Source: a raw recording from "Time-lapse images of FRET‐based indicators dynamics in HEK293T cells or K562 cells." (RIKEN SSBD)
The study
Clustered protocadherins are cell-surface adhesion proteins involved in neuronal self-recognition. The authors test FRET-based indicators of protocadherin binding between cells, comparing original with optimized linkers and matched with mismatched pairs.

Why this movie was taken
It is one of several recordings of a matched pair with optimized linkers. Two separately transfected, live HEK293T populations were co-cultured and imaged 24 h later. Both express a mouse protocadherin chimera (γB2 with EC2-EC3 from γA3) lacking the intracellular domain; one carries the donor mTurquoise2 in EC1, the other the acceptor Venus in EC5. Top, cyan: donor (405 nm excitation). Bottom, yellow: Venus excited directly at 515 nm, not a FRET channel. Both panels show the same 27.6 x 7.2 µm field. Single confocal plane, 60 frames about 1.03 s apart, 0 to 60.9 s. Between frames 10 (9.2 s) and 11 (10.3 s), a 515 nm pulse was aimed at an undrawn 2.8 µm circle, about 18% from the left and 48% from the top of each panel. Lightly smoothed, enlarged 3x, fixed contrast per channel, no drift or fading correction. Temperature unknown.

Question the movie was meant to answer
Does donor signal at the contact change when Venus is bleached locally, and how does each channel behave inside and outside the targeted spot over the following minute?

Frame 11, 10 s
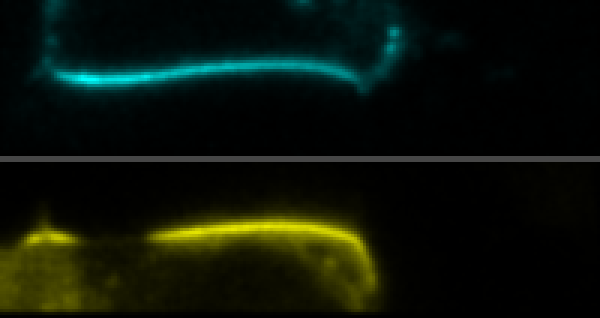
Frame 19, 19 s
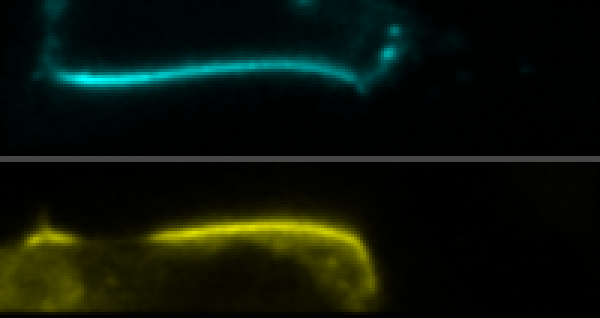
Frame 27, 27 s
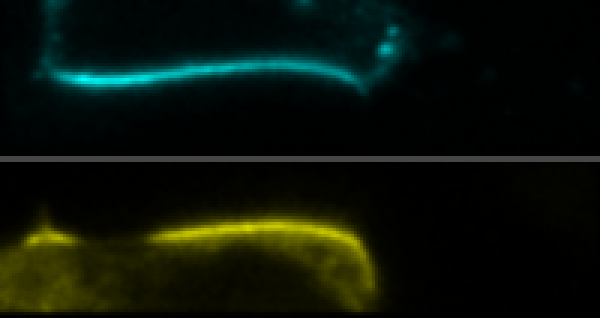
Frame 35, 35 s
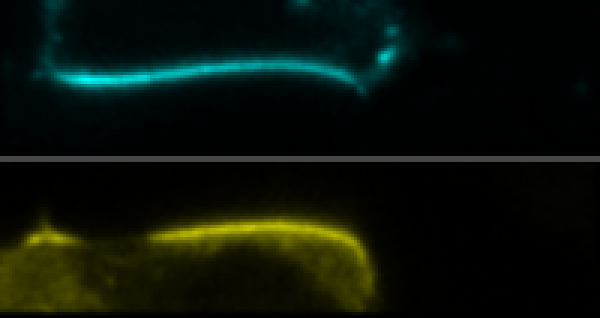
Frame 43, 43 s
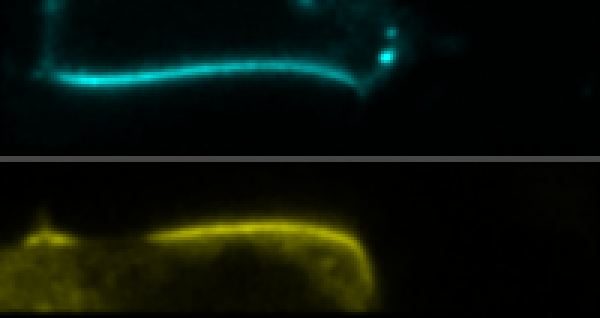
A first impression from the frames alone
Venus-tagged protocadherin without its intracellular domain stays almost immobile along the contact for about 51 s. Seen: the gap keeps its width, darkness and flank positions from 10.3 to 60.9 s while the donor band stays continuous. Established: a freely diffusing membrane protein would usually begin to fill a gap a few micrometres wide within this time. Inference: ectodomain contacts in trans, cis or both probably restrain the protein, because the intracellular domain is missing. The earlier note that mismatched recordings also kept dark gaps argues against matched trans binding as the only cause. Crowding in a narrow cleft or cis assembly is an alternative.

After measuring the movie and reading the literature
Tailless protocadherin barely moves along cell contacts
In all six cell contacts measured, a bleached patch of tail-less protocadherin was hardly refilled from the sides during about 50 seconds, including two contacts whose partner cells carried a form it is not supposed to bind; why it is held was not tested.

What could not be tested comes first. No opened movie bleaches a free edge or an unrelated membrane protein, and no mutant or calcium removal is available, so the cause of the slowness is open. What is seen is the slowness itself, in 6 of 6 contacts.

A freely mobile membrane protein should begin to fill a gap about 3.5 µm wide within a minute. In the main movie, Venus in the gap stood at 5.9% of its starting level after the pulse and 6.5% at the end, corrected for background and fading. The edges blurred slightly, which fits diffusion at 0.0004-0.002 µm²/s whichever edge, width or background rule is used, with drift allowed. Simulations recover faster movement when it is put in, and intracellular Venus under the gap partly refilled within about 20 s. The donor band stayed and remained brightened, so focus was kept. A minor quick pool is not excluded: depending on background it fits as -2 to 13% here and up to 30% in the movie with bright cytoplasm beside the contact.

The five other movies agree: D is at or below 0.0033 with two-sided background, and at most about 0.01 in the worst case. Two of these are mismatched pairs, where the donor barely brightens (0.995 and 1.056). So matched binding between the two imaged cells does not look necessary. This rests on two contacts; one has short flanks, the other is about four times more mobile than the main movie.

Being in an adhesive contact is not enough to explain it: LI-cadherin in HEK293 contacts recovers fully at 0.124 µm²/s. The missing tail cannot be the tether, and E-cadherin and paranodin become more mobile when their tails are removed. Extracellular packing is attractive because γB4 without its intracellular domain forms an ordered array at HEK293 contacts. Against it, mismatch is expected to stop chain growth, no array is visible, and Venus sits in EC5, which matters for that array. Crowding, overexpression or low temperature remain nearly as likely.

The source paper (PMC8593154) uses the pulse to measure FRET; a Venus curve is probably plotted in Fig. 2d but mobility is not discussed in the text read. Slow adhesion proteins are well known, so this is a new case of a known kind: a tail-less γB2-type protocadherin, slow in matched and mismatched contacts. Deciding tests: bleach a free edge and a contact in one cell, an unrelated protein in the same contact, cis-interface mutants, and recordings of many minutes.

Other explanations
1. General limit (crowding in the cleft, overexpression, membrane fences, low temperature), about 35%. For: matched and mismatched alike; temperature unknown; a non-binding E-cadherin mutant still had a 31% immobile fraction. Against: most of that mutant stays mobile; LI-cadherin is fast.
2. Weak heterophilic or other partner binding holding the mismatched acceptor, about 12%. For: in mismatched chimera-γB2_04, Venus is brighter along the donor contact, donor rises slightly (1.056). Against: the source paper reports no FRET for different pairs.
3. Matched trans binding between the two imaged cells as the only cause, about 5%. For: donor rises 1.10-1.41 in 4 of 4 matched movies. Against: 2 of 2 mismatched are slow too.
4. Photodamage by the full-power pulse, about 3%, untested.
5. Focus, fading, drift or display hiding recovery, under 3%: excluded by flank normalisation, donor persistence and drift-free fits.

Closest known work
Nearest: PMC11830823 (opened): γB4 without intracellular domain forms an ordered zigzag array at HEK293 contacts. Same: γ-protocadherin, same truncation, similar cells. Differs: EM structure, no mobility result found, γB4; no mismatched contacts in the parts read. Left as new: a mobility measurement for a tail-less γB2-type protein, in matched and mismatched contacts.
PMC3478510 (opened): LI-cadherin FRAP in HEK293 contacts, D 0.124 µm²/s, full recovery: same assay, opposite outcome. It quotes classical E-cadherin values down to 0.0007 µm²/s and up to 90% immobile in plaques, so slow adhesion proteins are not new.
PMC4728362 (opened): deleting the E-cadherin tail raises mobility; opposite tail dependence.
PMC2500017 (opened): Neuroglian/Neurexin IV nearly immobile at septate junctions, dependent on cytoplasmic scaffolds; tail-less paranodin 60% mobile.
PMC8901172 (opened by keyword): cis/trans chains and mismatch termination; no FRAP hit.
PMC5106212 (opened by keyword): ectodomain structures; no mobility hit.
PMC8593154 (opened): source paper.

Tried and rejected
- First bootstrap returned D = 0 even for simulated D = 0.1 (zero smoothing mishandled); its D values are void, redone in checks. Its mixture fits did not use D = 0 and are valid: fast pool (D 0.12, background-subtracted) -2, 5, 9, 11, 13 and 5% for main, 190415_01, γB2_06, 190417_08, mismatched _04 and _07; without subtraction 10, 12, 8, 30, 15 and 12%. These go against 'no mobile protein' and are why the 5% limit was withdrawn.
- Free-edge mobility: spot barely reaches the free membrane, and signal changes there irregularly; no usable control.
- Contact fading faster than free edge in the main movie (0.682 against 0.761): edge moves; not used.
- Lasting donor brightening as proof of donor immobility: rejected, it follows the acceptor pattern.
- Unsubtracted 190417_08 fits: bright refilling cytoplasm beside the contact inflates D.

